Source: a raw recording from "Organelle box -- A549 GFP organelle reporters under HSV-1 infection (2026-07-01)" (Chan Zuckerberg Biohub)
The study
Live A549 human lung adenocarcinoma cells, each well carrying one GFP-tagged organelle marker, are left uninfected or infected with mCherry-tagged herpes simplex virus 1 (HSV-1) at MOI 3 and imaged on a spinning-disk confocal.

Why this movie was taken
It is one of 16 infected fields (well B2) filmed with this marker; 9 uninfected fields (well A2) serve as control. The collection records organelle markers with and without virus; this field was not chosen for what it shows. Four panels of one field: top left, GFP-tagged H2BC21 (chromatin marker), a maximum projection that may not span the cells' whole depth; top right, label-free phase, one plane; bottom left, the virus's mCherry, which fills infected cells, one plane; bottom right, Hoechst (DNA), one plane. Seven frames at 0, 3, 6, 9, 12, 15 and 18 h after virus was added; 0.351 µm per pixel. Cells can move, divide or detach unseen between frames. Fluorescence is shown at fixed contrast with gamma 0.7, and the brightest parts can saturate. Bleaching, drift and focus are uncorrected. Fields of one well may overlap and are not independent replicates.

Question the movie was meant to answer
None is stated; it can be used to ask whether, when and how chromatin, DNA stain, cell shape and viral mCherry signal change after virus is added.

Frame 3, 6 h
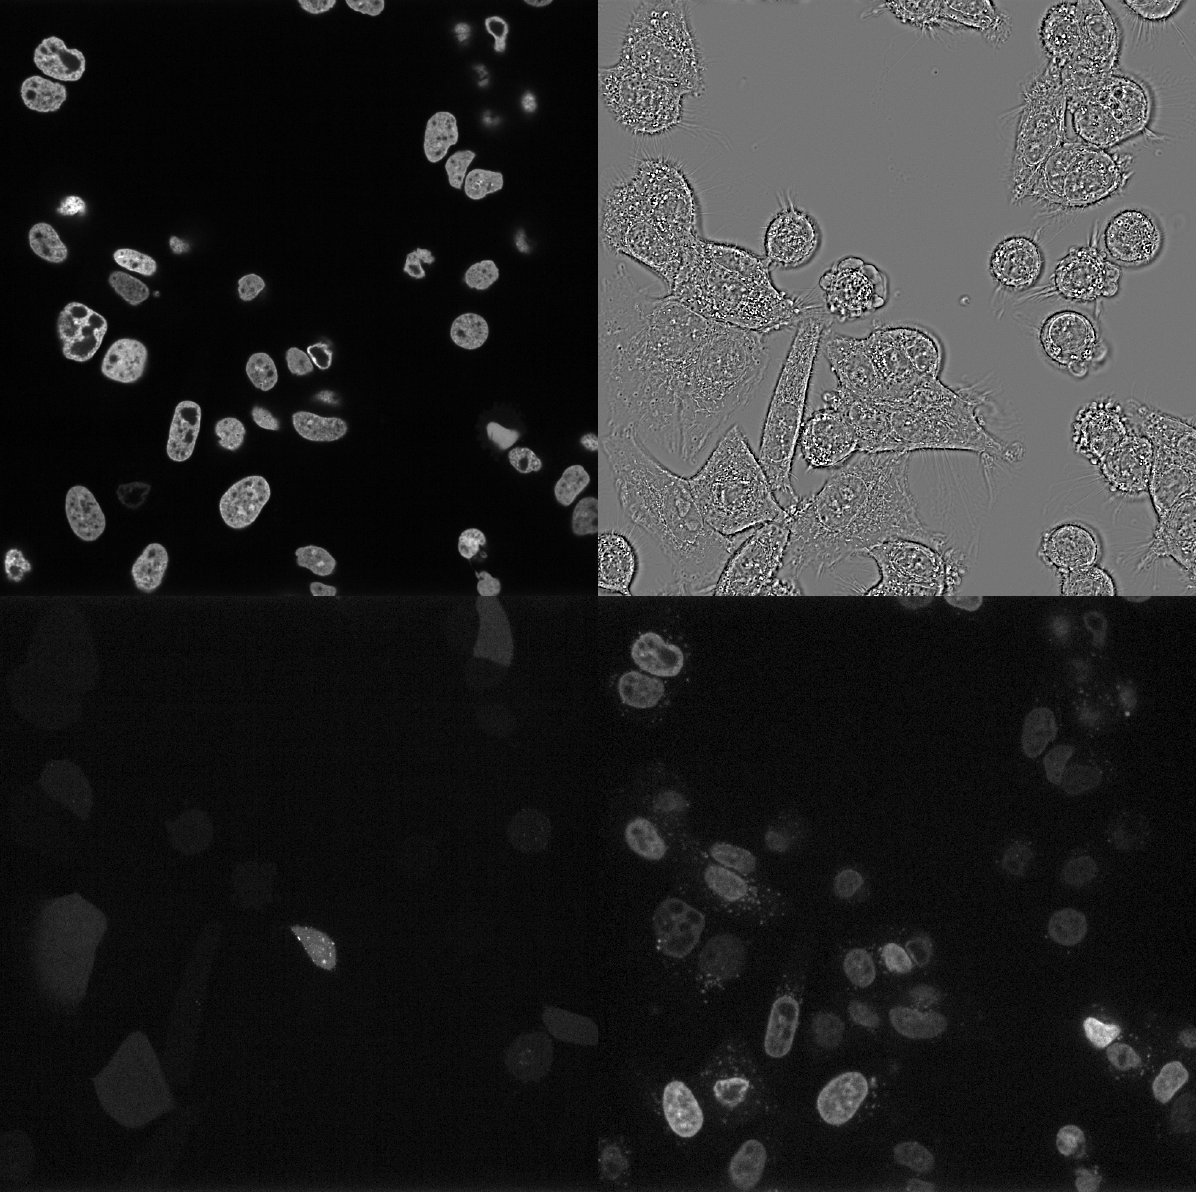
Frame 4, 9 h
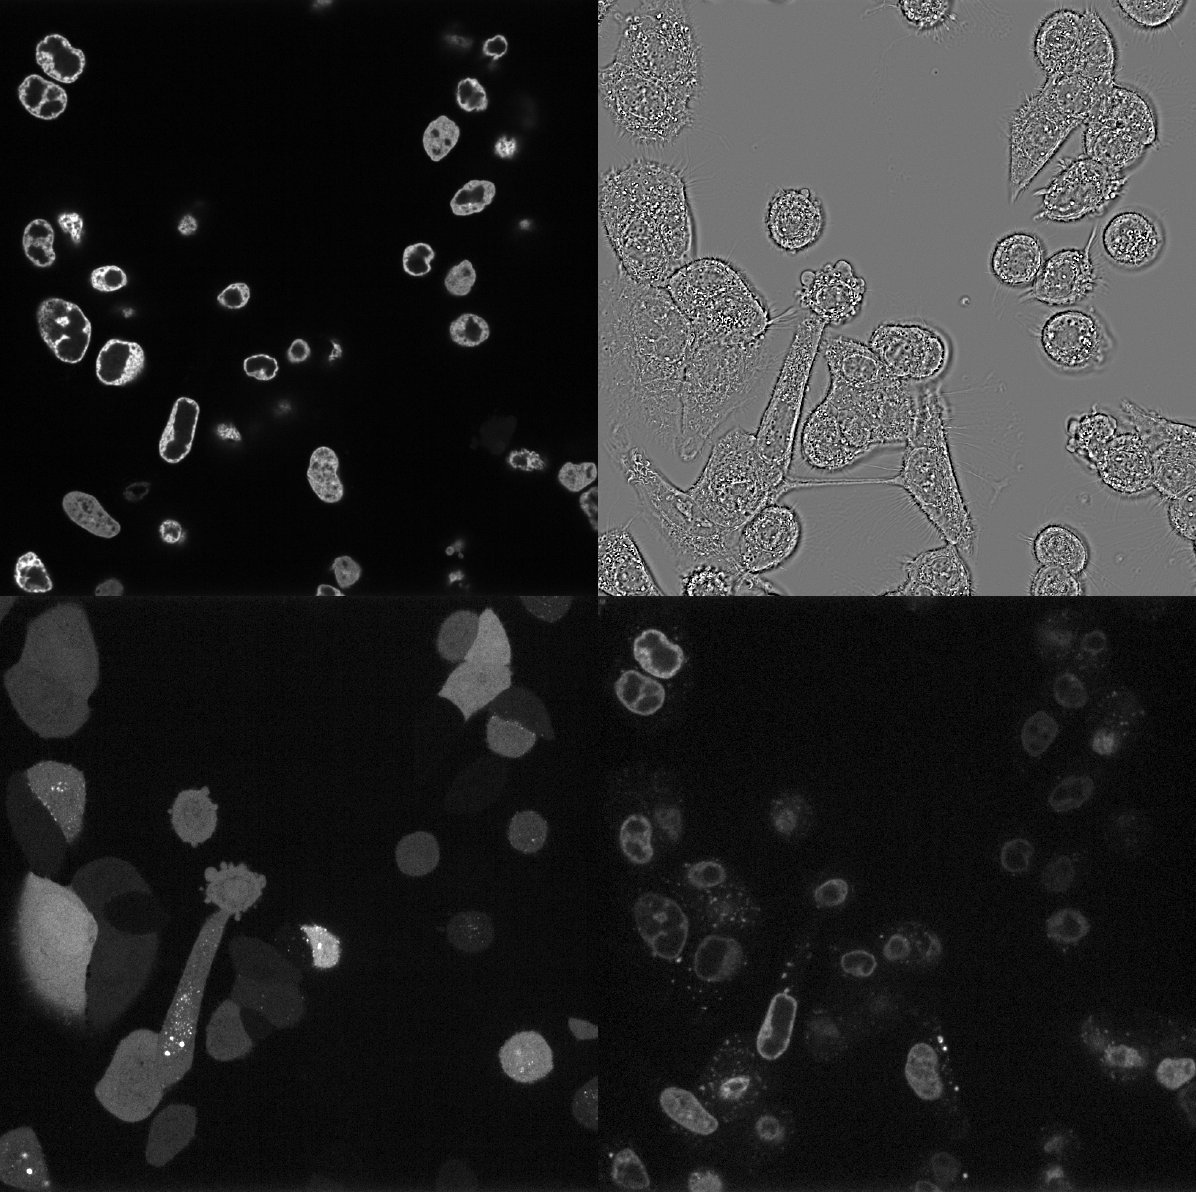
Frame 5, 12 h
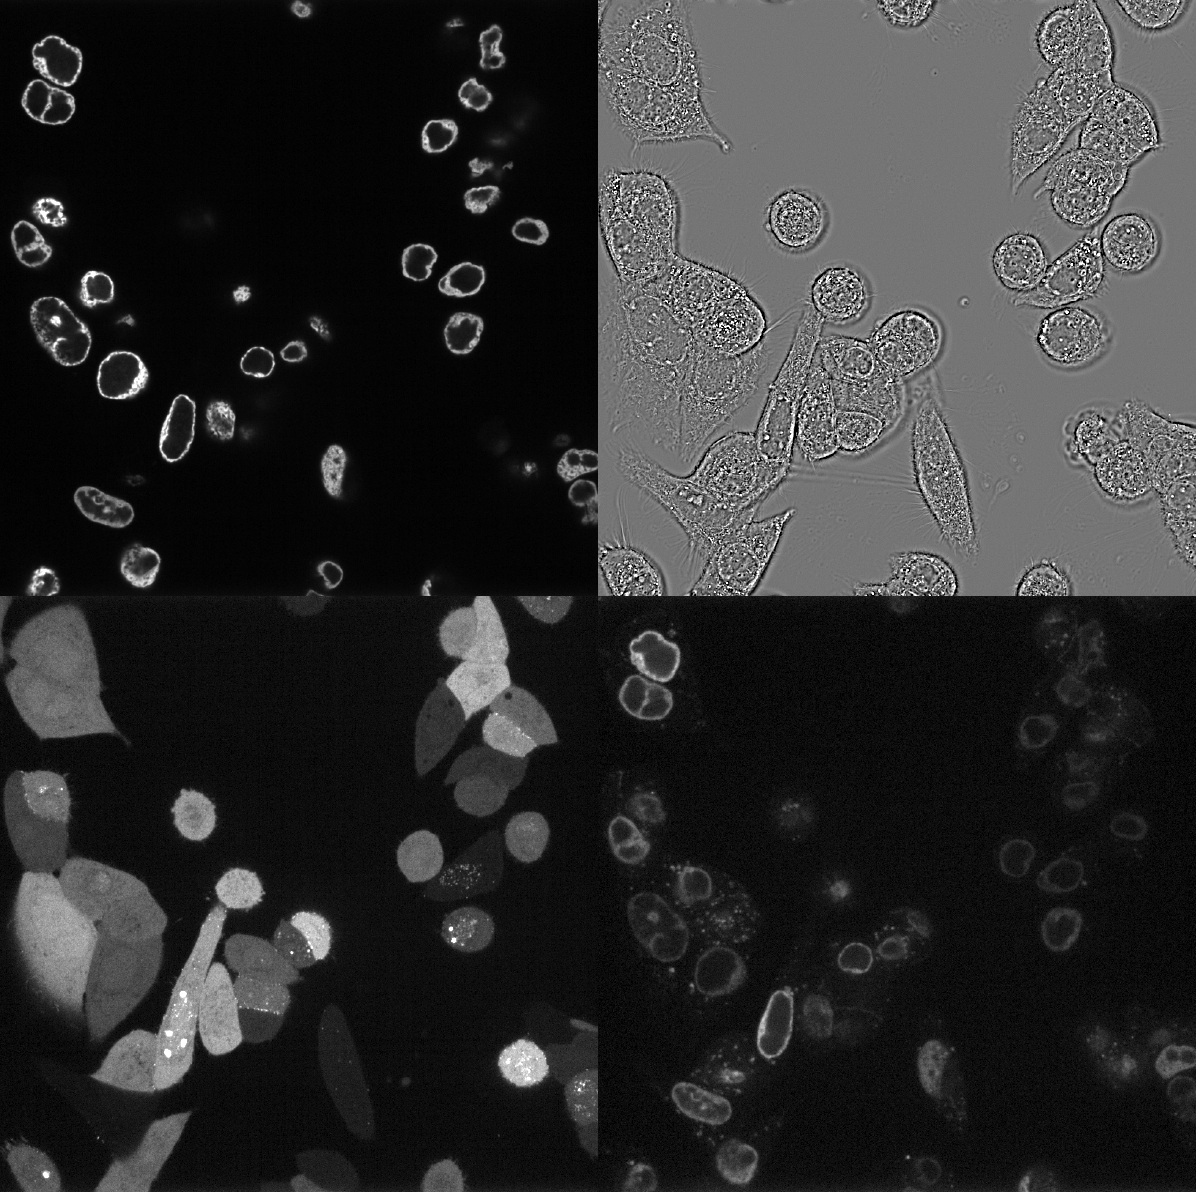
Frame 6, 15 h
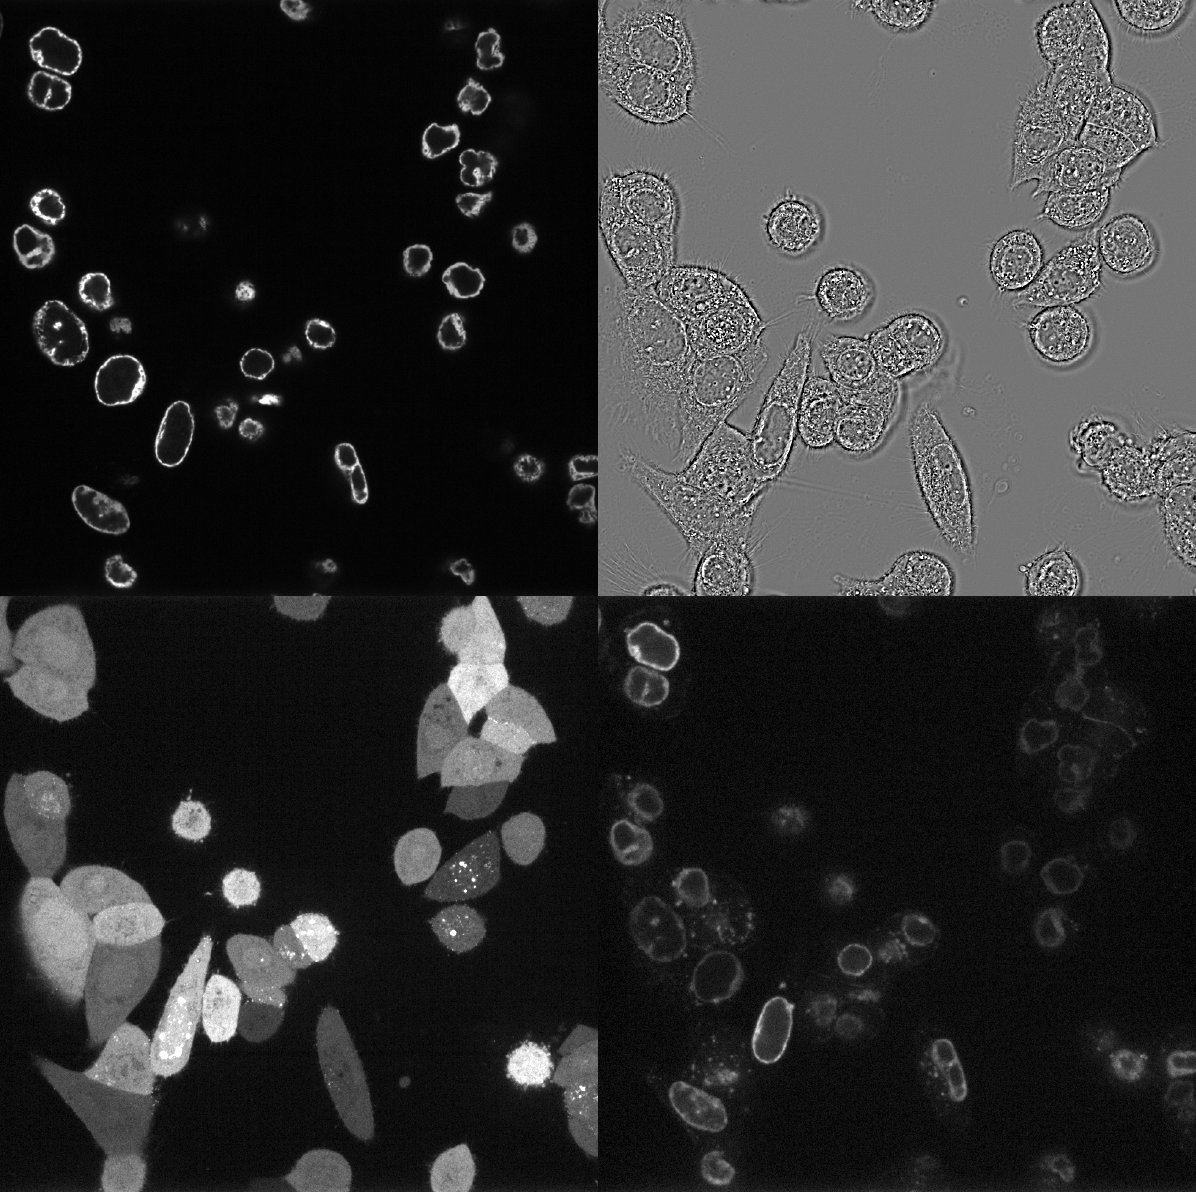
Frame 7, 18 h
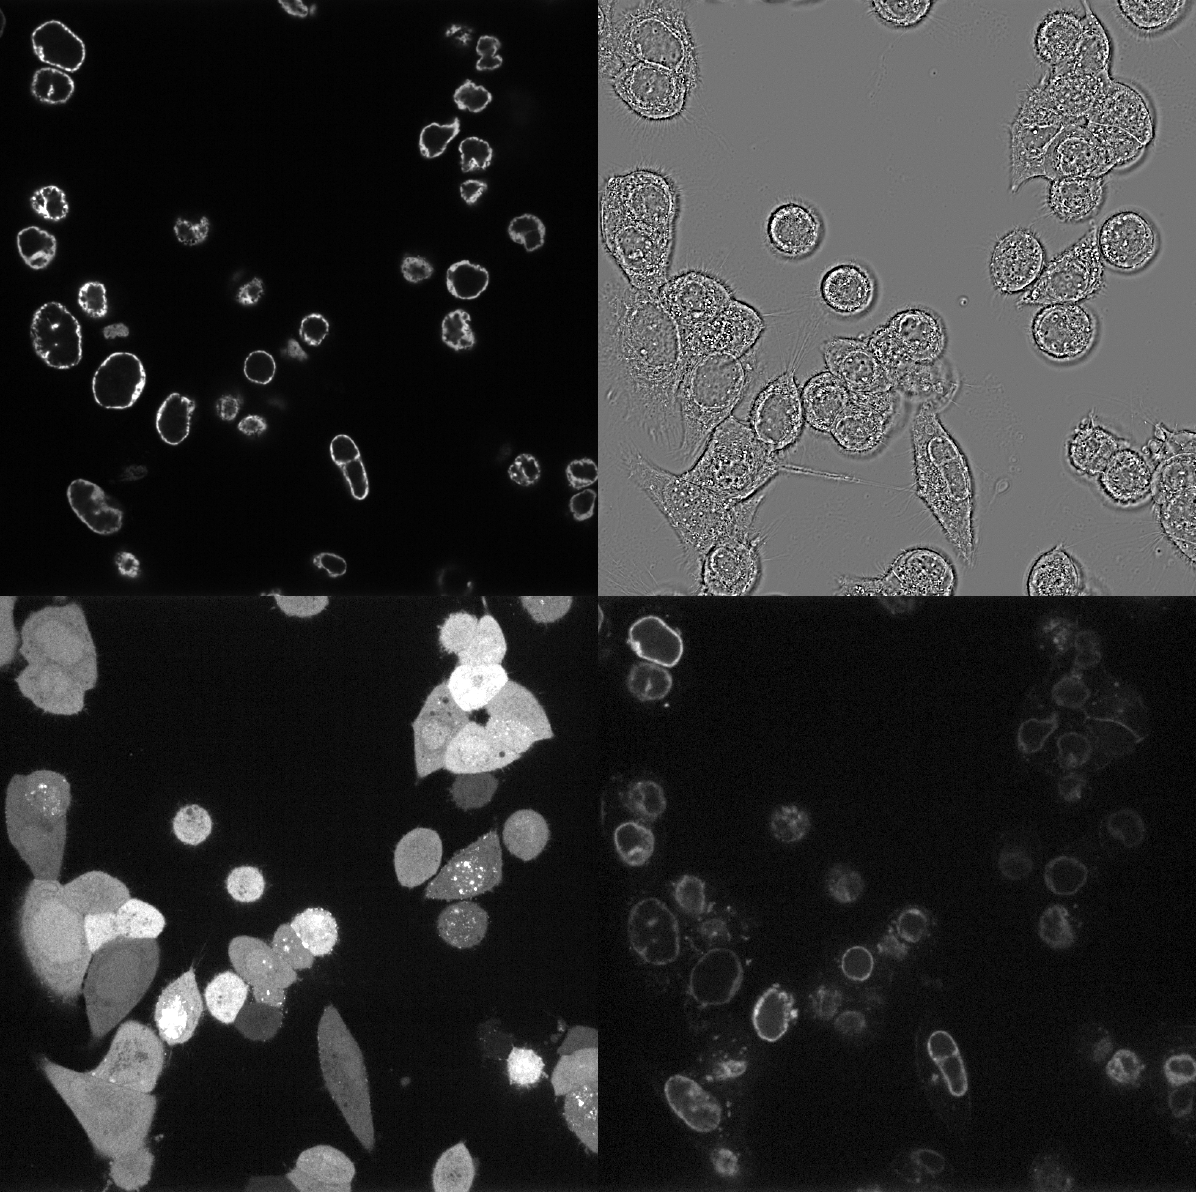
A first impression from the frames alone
Nuclear mCherry puncta form independently of total mCherry level. The kite-shaped cell carries many bright nuclear puncta at 12 h while its diffuse mCherry is among the dimmest in the field. The large left-island cell is among the brightest by 9 h and stays almost uniform to 18 h. If the puncta were simple overexpression aggregates, the brightest cells should form them first. Their formation may instead depend on infection stage, the makeup of the viral compartment, a partner protein, or a different share of fused and free mCherry. One plane can miss puncta, but the bright cell stays smooth over several frames.

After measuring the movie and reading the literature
Red nuclear specks only loosely follow infected-cell brightness
In herpes-infected lung cells, red specks form in a minority of nuclei, mostly after the nucleus hollows out, and a cell's overall red brightness predicts them poorly, though small specks are hard to see in the brightest cells and a weak link remains possible.

Herpes simplex virus pushes host chromatin to the nuclear rim and leaves a hollow, taken to be the viral compartment. In this movie some hollows fill with bright mCherry specks while neighbours glow evenly. The first reader proposed that specks form independently of total mCherry.

The strongest evidence against full independence comes first. When the kite cell's small 12 h specks are pasted into smooth nuclei, they are found in 95% of dim nuclei but 25% of the brightest, so bright cells can hide small specks. A fixed-height count rises with brightness, from 7 of 71 to 14 of 45 nucleus-frames (p=0.006, mostly from 12 h), although some of those 14 are mottled round cells.

The examples are nevertheless real. The kite is intact and speck-free at 9 h; at 12 h it is hollow, has 13 spots and is 4th dimmest of 28. The cell below has 8 spots and is 2nd dimmest. The large left cell is brightest at 9 h and shows no spot through 18 h; large specks would have been seen in that plane, small ones perhaps not. Across four infected fields of one well, noise-scaled counts are flat with brightness (17/71, 15/78, 18/77, 9/49, 11/45; p=0.95), and so are counts of large, clear specks when pooled (p=0.94). Aligned to hollowing, correlations are 0.17 or smaller. Two uninfected fields gave 0 of 518. The fair statement is that brightness predicts specks poorly, with a weak positive link not excluded.

Hollowing matters more: 71 of 300 hollow nuclei are speckled versus 8 of 84 intact. It is not an absolute order, since two tracks scored positive earlier, both doubtful on images. Nor does it seem sufficient: 51 of 81 tracked nuclei hollowed without scoring two specks.

Speckled nuclei are accompanied by more specks outside the nucleus, even at fixed height and with brightness held constant (partial rho 0.31-0.39). One nearly dark cell beside a speckled one shows specks before its own glow, as if particles had been passed on, but this is one cell in one plane. These patterns suggest a tag on a viral structural protein. They do not prove it: the record names no fusion.

The closest opened paper, PMC3432071, reports fluorescent VP26 aggregates in a fraction of infected nuclei, varying with tag, cell type and time. The phenomenon is probably this known one; only the live per-cell comparison is added. The construct's identity, mCherry z-stacks and capsid staining would decide.

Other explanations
1. Infection stage alone (about 10%). Hollowing usually comes first, but 51 of 81 tracked nuclei that hollowed were never positive in a scored frame; by onset time 7/13 (6 h), 11/33, 8/23, 4/12 were. The earliest group is highest, so stage contributes possibly; 3 h sampling and unseen small puncta weaken the test.
2. Masking by glow plus a single plane creates most of the apparent independence (about 20%). Shown for small puncta in the brightest class; not for large ones.
3. Mixed fused and free mCherry, by mixed genomes or cleavage (about 15%). Fits smooth beside speckled cells; untested.
4. Pure overexpression aggregation (about 5%). Dim positive cells and flat n6 speak against it; the fixed-height trend (p=0.006) speaks for some dose effect.
5. Bleed-through, autofluorescence or debris (under 2%). 0/518 control nucleus-frames positive.

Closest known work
Nearest opened: PMC3432071. HSV-1 with fluorescent VP26. Same: nuclear aggregates in a fraction of cells, depending on tag, cell type and progression; Fig. 4 scores none, single, grainy or aggregate (25% of nuclei at 6 h, 70% at 10 h for GFPVP26-gDmRFP; first aggregates by 12 h in untagged virus); aggregates lack ICP8 and PML signal; labelled particles spread to neighbouring cells; expression level argued against as the cause of two construct differences. Differs: mostly fixed Vero cells and a known fusion. Left as new: in live A549 cells, a per-cell comparison of puncta with diffuse signal and chromatin hollowing (not found in the passages read).
PMC5977239 (opened by passages): HSV-2 VP26-mNeonGreen; nuclear, cytoplasmic and membrane signal; says earlier fluorescent VP26 viruses aggregated and some reverted to non-fluorescent. Differs: no aggregates with its tag.
Not opened, titles and abstracts only: PMC8673650 (live capsid tracking against chromatin); PMC3033373 (PML cages trapping VZV capsids); PMC6570482 (single-cell HSV-1 heterogeneity).

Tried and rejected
Corrected from the first draft: 'no tracked nucleus had puncta before hollowing' was wrong. That held only for a subset of long tracks; in all tracks 2 were positive earlier, and 2 of 93 nuclei were positive 3 h before onset. On images one is an out-of-focus nucleus overlapped by a neighbour, the other is the nearly dark cell of a check. Of the 9 intact positives listed in a check (including one at 12 h in each of these tracks), several are blurred or mottled round cells. 'Independent' reduced to 'loosely related'.
Also tried: diffuse level in ever- versus never-positive tracks, no difference at 12 or 15 h (p=0.41, 0.98); noise-scaled threshold alone rejected as unfair to bright cells, replaced by two thresholds plus implants.
Could processing produce it? GFP is a projection and mCherry one plane, so spots may lie over or under a nucleus and specks can be missed; size reduction and saturation blur or clip bright specks; 3 h sampling hides transient ones. These can create false smooth cells, but not the bright specks, which are absent from controls. Tracks were automatic and mostly not hand-checked; repeated frames were pooled, so p values are optimistic; many tests were run without correction.

